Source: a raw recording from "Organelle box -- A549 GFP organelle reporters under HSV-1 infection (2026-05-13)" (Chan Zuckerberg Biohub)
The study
Live human A549 lung adenocarcinoma cells, each well carrying one GFP-tagged organelle marker, are left uninfected or infected with mCherry-tagged herpes simplex virus 1 (HSV-1) at MOI 3 and imaged on a spinning-disk confocal.

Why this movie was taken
It is one of 15 infected fields in well C3 with the COG8 marker; 9 uninfected fields in well D3 are the control. The collection lets organelles, cell shape, virus signal and nuclei be compared in the same cells over time. Top left: GFP-COG8, a Golgi apparatus marker, as a maximum projection that may miss part of the cell depth. Top right: label-free phase reconstructed from brightfield, one plane. Bottom left: viral mCherry, which fills infected cells, one plane. Bottom right: Hoechst (DNA), one plane. There are only 8 frames, at 0, 3, 6, 9, 12, 15, 18 and 21 h after virus was added; cells can move, divide or detach unseen between them. Scale 0.352 µm per pixel. Fluorescence contrast is fixed, with gamma 0.7; the brightest parts can saturate. Bleaching, drift and focus are uncorrected. Fields of one well may overlap and are not independent replicates.

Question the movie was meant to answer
Do the COG8 signal, cell shape, viral mCherry and nuclei change over 21 h after HSV-1 is added, and if so when and in which cells?

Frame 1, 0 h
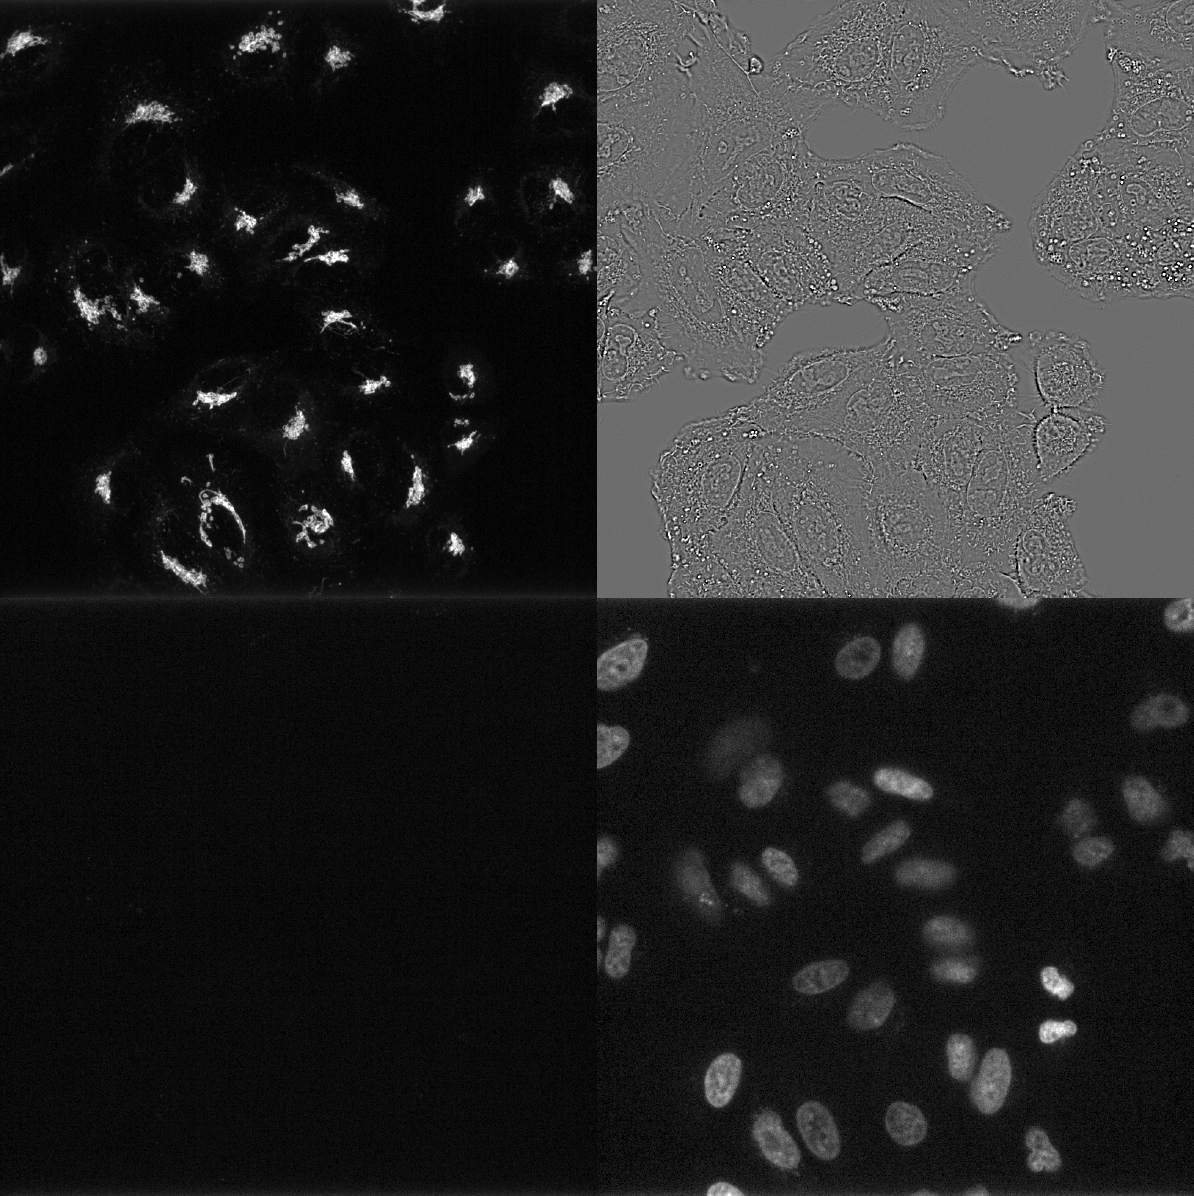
These A549 cells, lung epithelial in origin, grow as flat, spread islands with bare substrate between them. GFP-COG8 marks their Golgi: COG8 is a subunit of the COG complex, which tethers vesicles recycling enzymes within the stack and so helps maintain glycosylation. Microtubules and dynein normally gather the stacks into one ribbon beside the nucleus, and most cells here have that compact juxtanuclear cluster. A few large cells carry longer ribbons curving along the nucleus, so Golgi shape already varies before any viral effect.

Two neighbours joined by a narrow contact have small, bright, condensed nuclei, each with Golgi pieces on opposite sides. They are probably daughters finishing division, their Golgi still reassembling, so the culture is cycling and scattered Golgi alone is not proof of infection.

HSV-1 must enter, send its genome to the nucleus and express genes before mCherry can accumulate. Viral mCherry is at background everywhere, as expected at 0 h, and the oval nuclei and intact cell margins look healthy. From other work, HSV-1 forms replication compartments in the nucleus, sends its glycoproteins through the Golgi, acquires its envelope from trans-Golgi or endosomal membranes, and can disperse the Golgi. The experiment asks whether, when and in which cells such changes follow. At MOI 3, about 95% of cells should receive infectious virus if the titre holds for A549.

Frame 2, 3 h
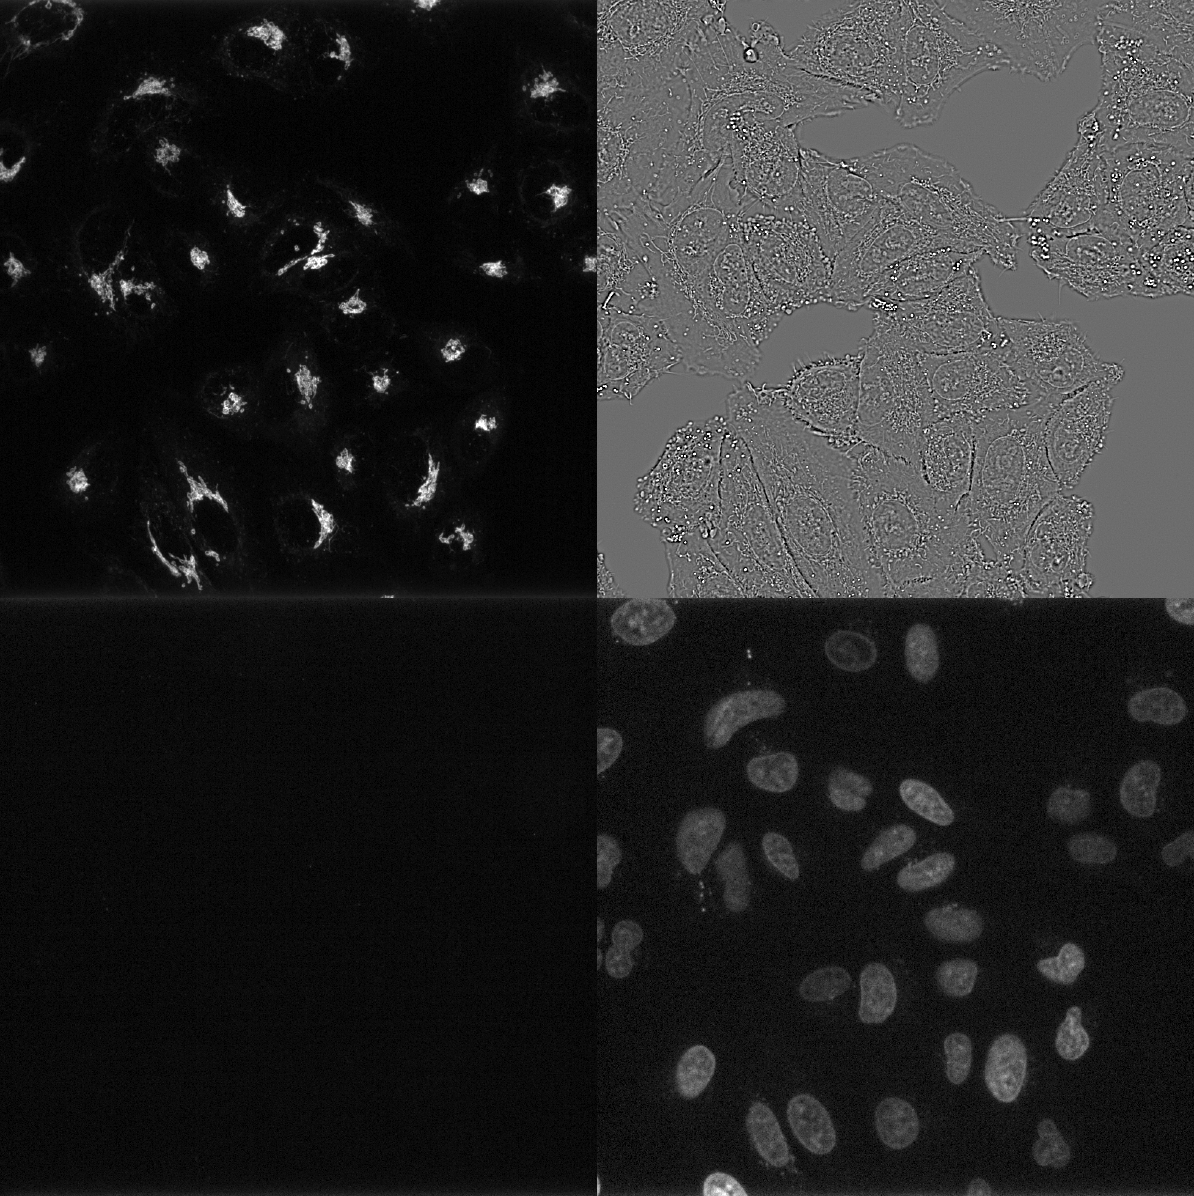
The two presumed daughters have left division: their nuclei have expanded and dimmed as the chromatin decondenses, though both are still lobed, and the cells have flattened into the sheet. Each has gathered its Golgi from separate pieces into one compact cluster, supporting the earlier reading of post-mitotic reassembly and showing that microtubule-based Golgi gathering still works here.

Elsewhere, COG8 stays in compact juxtanuclear clusters or long perinuclear ribbons, with shape changes but no general dispersal. Cells keep crawling and spreading, and one extends a thin process to the neighbouring island, so adhesion and actin-driven motility look intact.

Viral mCherry remains at background. In other work, HSV-1 has usually entered and begun immediate-early transcription by 3 h, so infection may be under way without enough reporter to detect; this frame cannot show which cells are infected. Almost all nuclei keep evenly textured chromatin. One, in a large cell at the edge of the upper island, already has a dim interior and a brighter rim, possibly the first chromatin displacement, although focus could give the same look. Many others look sharper or dimmer, which uncorrected focus and bleaching could explain.

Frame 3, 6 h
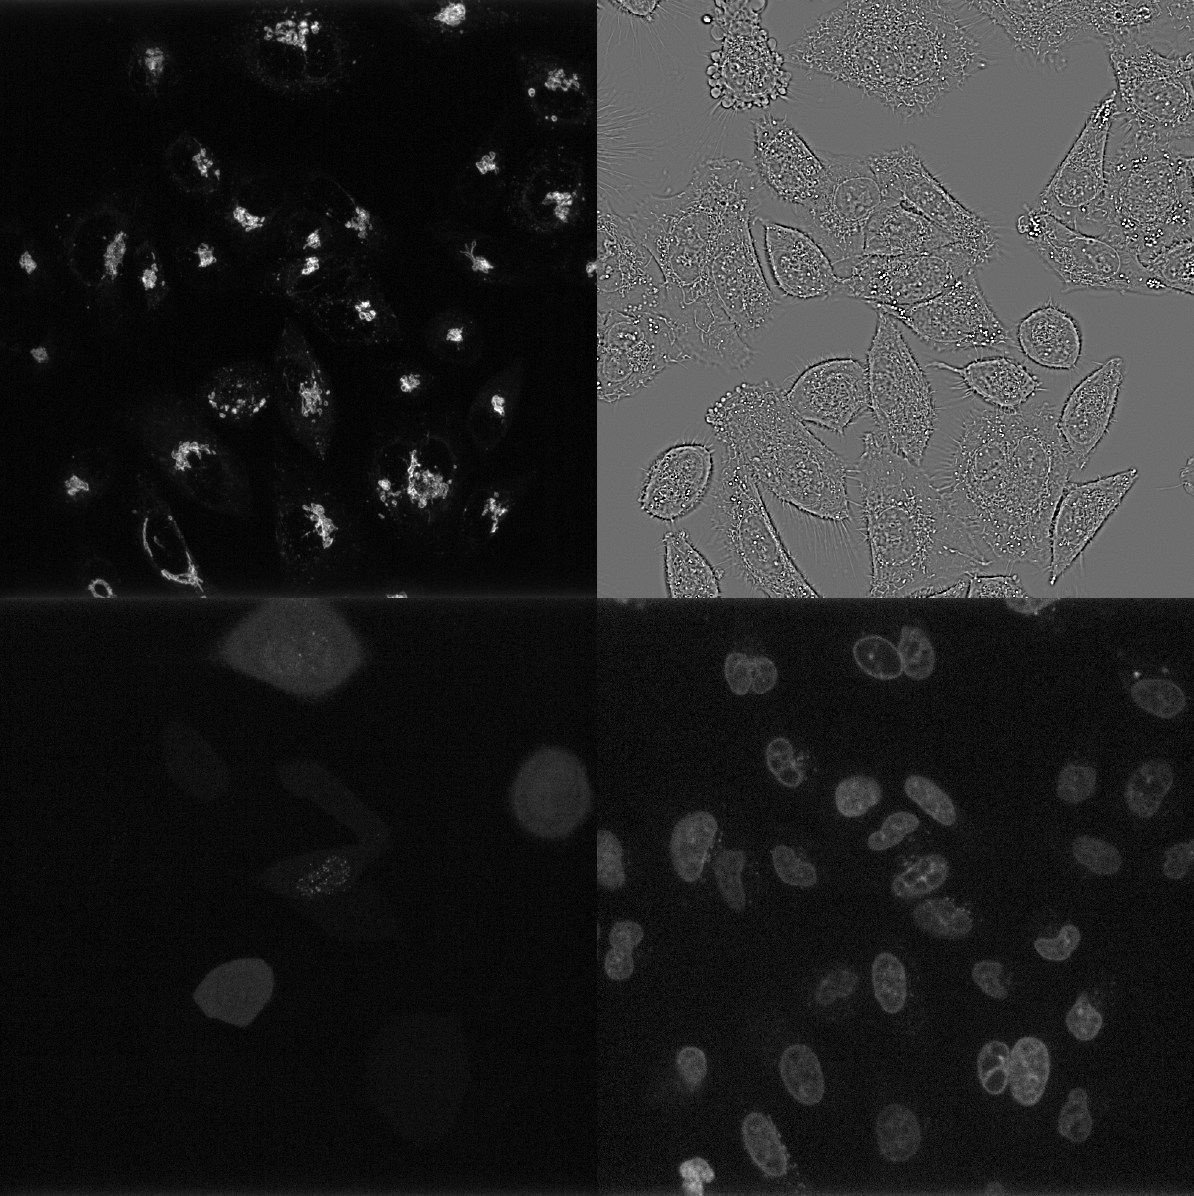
Infection has become detectable: about seven cells now make viral mCherry, three strongly and the rest faintly, so viral gene expression is not synchronous. Hollowed Hoechst patterns with brighter rims appear in several positive nuclei, as expected if growing viral replication compartments push chromatin aside. One such nucleus is filled with mCherry puncta and a strongly positive cell has finer ones, possibly sites where a tagged viral protein gathers.

The Golgi response is uneven. One strongly positive cell has broken its COG8 cluster into pieces scattered round the nucleus, while other positive cells keep juxtanuclear Golgi. Many clusters, including in mCherry-negative cells, now look swollen and ring-like; uninfected Golgi at 6 h do not.

Cells have retracted from their neighbours, leaving thickened edges and retraction fibres; one mCherry-negative cell is blebbing. Cell cover falls from about 75% to 63% of the field, while uninfected cells keep spreading, so an early effect of the inoculum, probably on adhesion and actin, is likely even before the reporter is detectable.

Two pairs of neighbours have probably fused. Each pair had two nuclei with separate Golgi at 3 h, one pair with a visible border between them. Each now shares one mCherry-positive outline with the nuclei pressed together, and in the upper pair the two Golgi have become one cluster.

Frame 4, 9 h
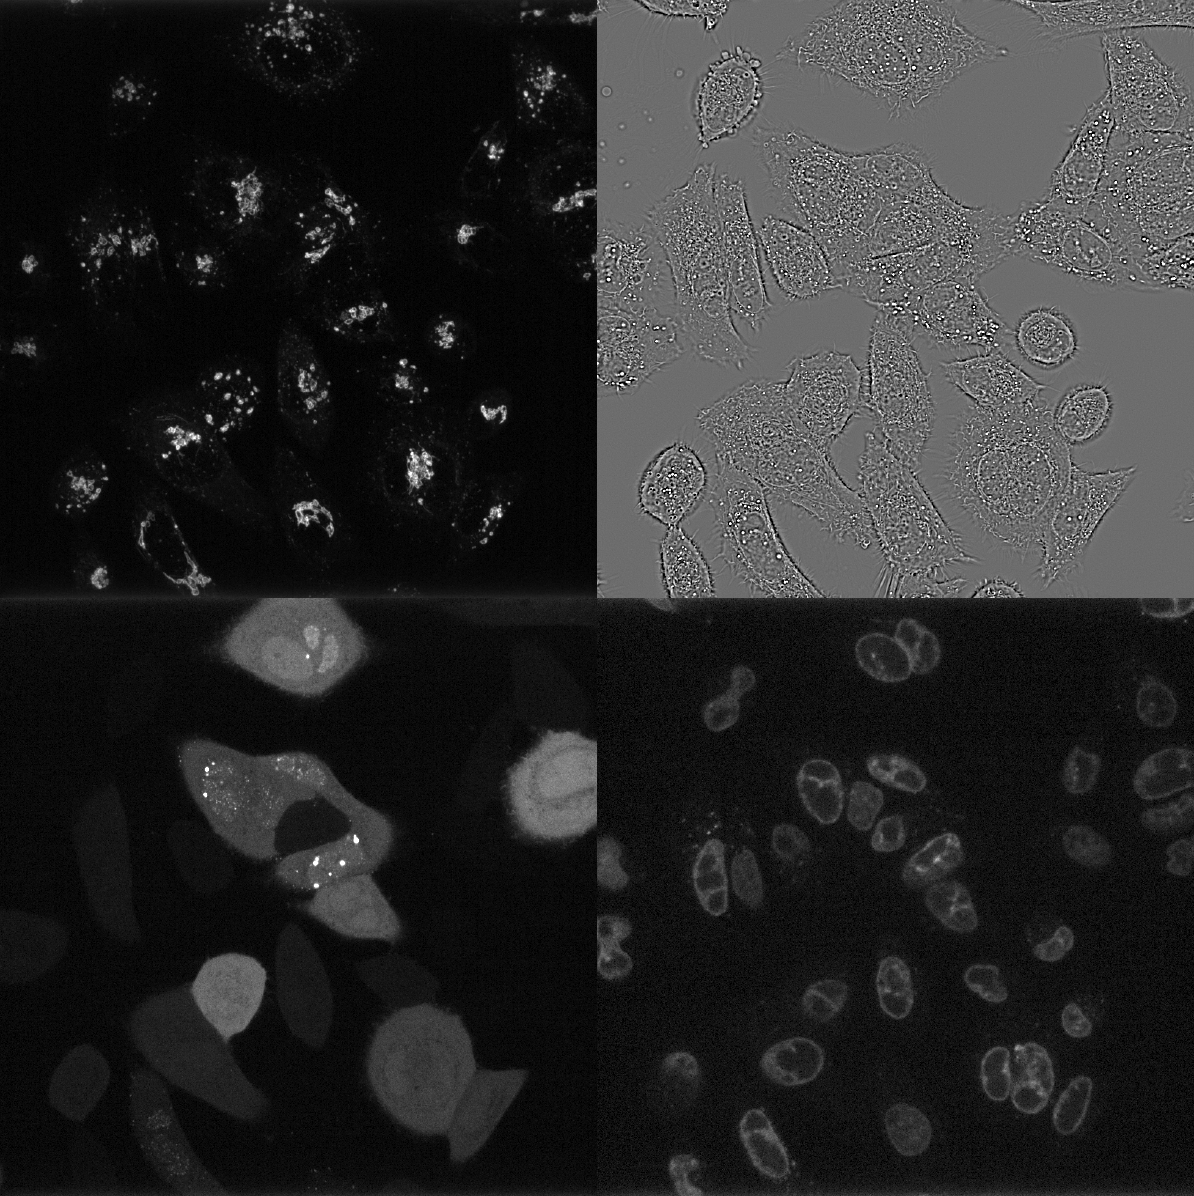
Viral gene expression has become detectable in most cells, up from about seven at 6 h, and the early positives have brightened. This staggered rise fits cells reaching viral gene expression at different times. Many nuclei now have peripheral or septate DNA around hollow interiors, a pattern absent from uninfected fields. In the large upper cell, mCherry fills two domains in such a nucleus, probably replication compartments that recruit or retain a tagged protein.

Cell fusion gains support. A faintly positive cell and its mCherry-negative neighbour at 6 h now lie in one evenly filled outline with two nuclei and a single COG8 cluster. The large lower binucleate cell has also drawn its two Golgi into one cluster by its nuclei, as expected if fused cytoplasm shares one microtubule system. Nearly equal mCherry continues into two more neighbours around a cell that is still almost dark, where fusion and tight contact cannot be told apart. Coarse mCherry foci have appeared there.

Golgi fragments are more widespread, including in faintly positive cells, while one strongly positive cell keeps a ribbon along its nucleus. Dispersal therefore does not simply track mCherry level.

Several retracted cells have spread again and rejoined neighbours, and the blebbing cell survives with faint mCherry, so retraction is reversible in individual cells. The island as a whole has not recovered: cells cover about 59% of the field, against 75% at 3 h.

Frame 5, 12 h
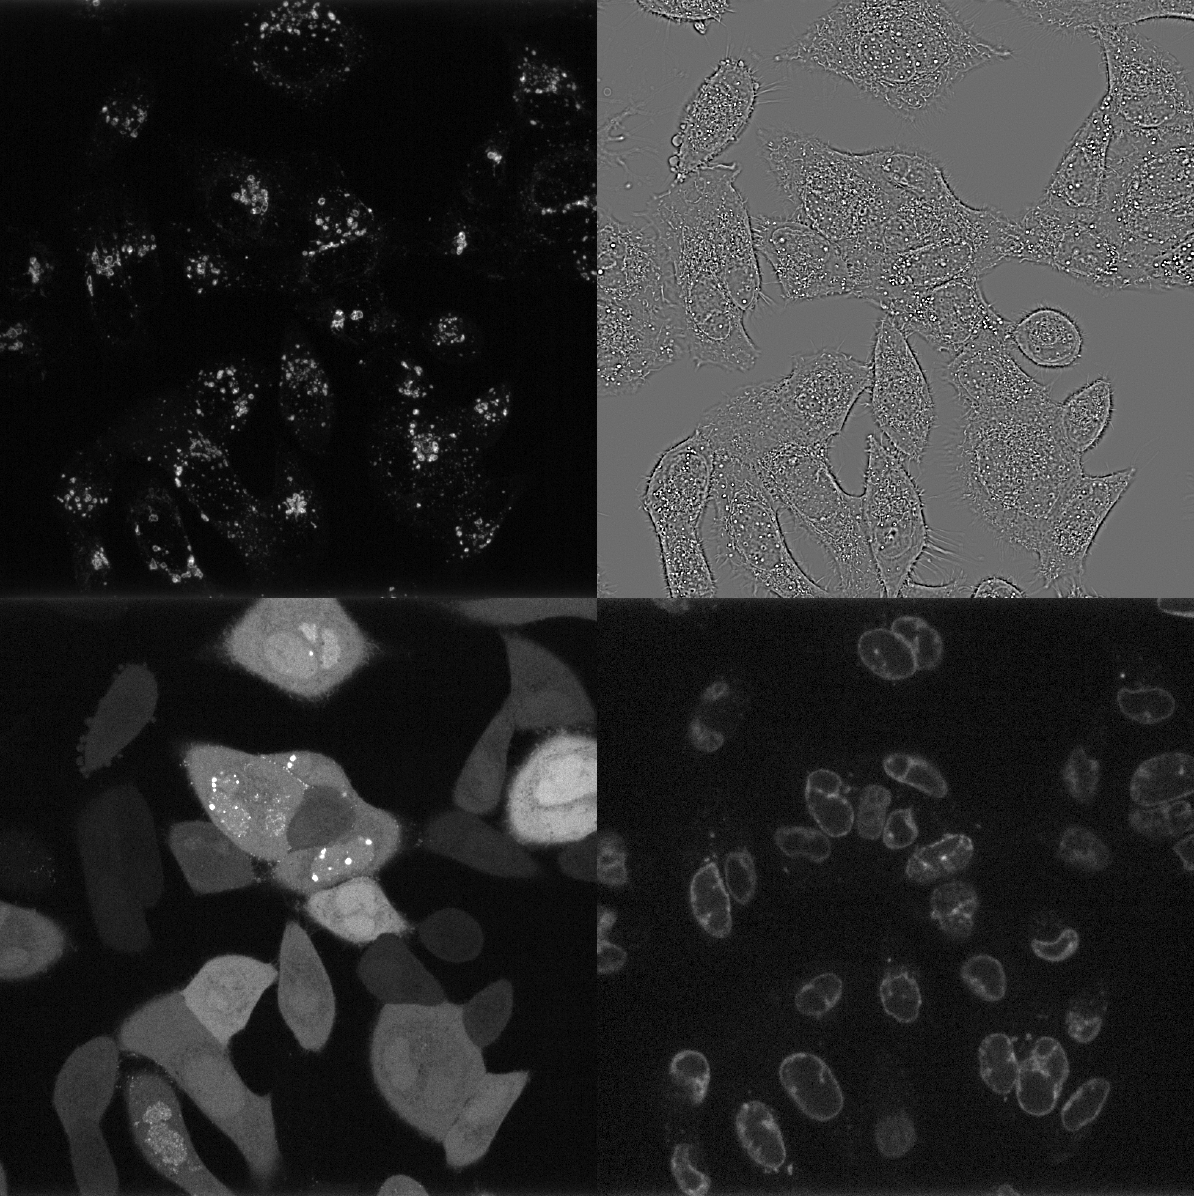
Viral gene expression has become nearly universal: previously dark or faint cells now make mCherry, though brightness still varies widely. This could reflect slow first-round infection or, for the latest cells, secondary spread.

The enclosed, formerly almost dark cell is now about half as bright as its neighbours and keeps a sharp border, so it remains separate. A dotted mCherry line and a slight step in brightness now divide the binucleate cell from one of the neighbours that looked continuous at 9 h, so fusion probably did not extend across the whole group. In other work HSV-1 directs particles to cell junctions, which might explain the dots. The binucleate cell itself still has no internal border, and both its nuclei contain mCherry speckles, which keeps the fusion reading for that pair.

Nuclear remodelling continues. More nuclei show rim-like DNA around larger interiors, consistent with replication compartments merging, and mCherry concentrates in several of them, as nuclear domains, coarse foci or dense speckles.

Golgi dispersal is advancing: the long curved ribbon at 9 h and several compact clusters are now fragments, even in faint cells, though a few clusters persist. Most cells stay attached and some have flattened, but two small cells remain compact, and the blebbing cell has lengthened to touch a neighbour while still blebbing. Fragments appear in spread cells too, so Golgi breakup does not require rounding.

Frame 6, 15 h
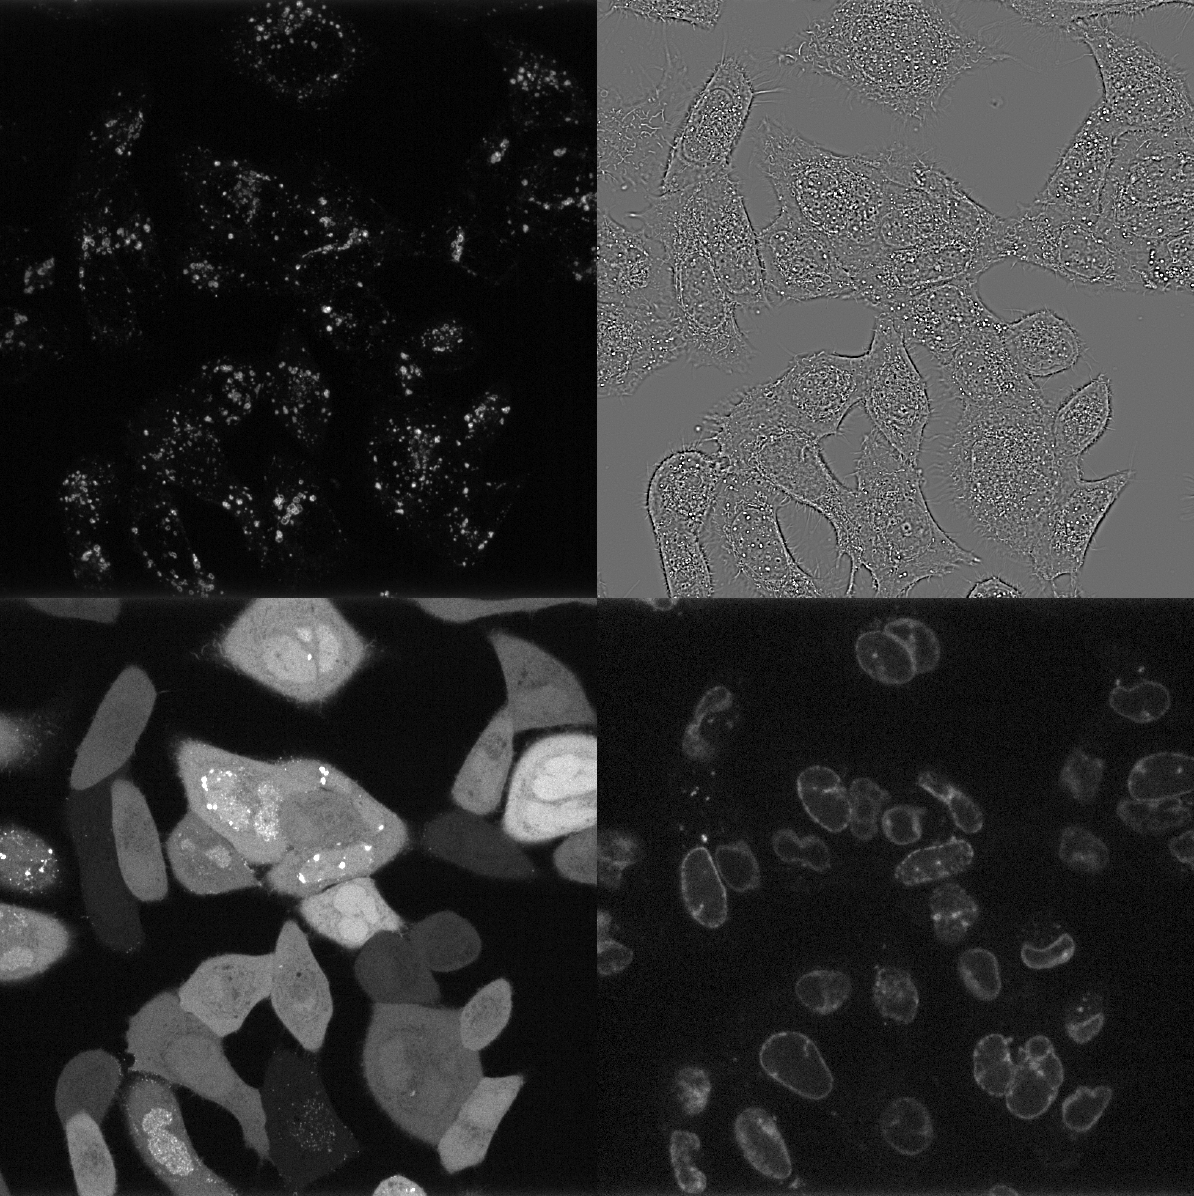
Infected cells keep building up viral protein without detaching, and the stagger between cells persists. Of two side-by-side cells equally faint at 12 h, one has brightened strongly while the other remains dim, so they are still separate and differ in how fast infection advances. A cell that was dark at 12 h now has nuclear mCherry speckles in a faint cytoplasm, and another, faintly speckled before, has coarse foci. Speckles may therefore mark an early stage of tagged protein gathering in the nucleus.

In the central group, the dotted line has gone and the enclosed cell has risen from about half to roughly four-fifths of its neighbours' brightness. Its border is softer but still traceable, so its own viral expression catching up is the simpler reading, with partial mixing or overlap not excluded. The binucleate cell keeps two mCherry-rich nuclei in one undivided cytoplasm.

COG8 clusters have loosened further into scattered puncta, notably in the central group and the large lower cell, suggesting continued Golgi dispersal. Compact clusters survive in a few cells, including a faint one. The last rounded cell has spread and joined its neighbour, and the former blebbing cell is smooth-edged, so adhesion still works.

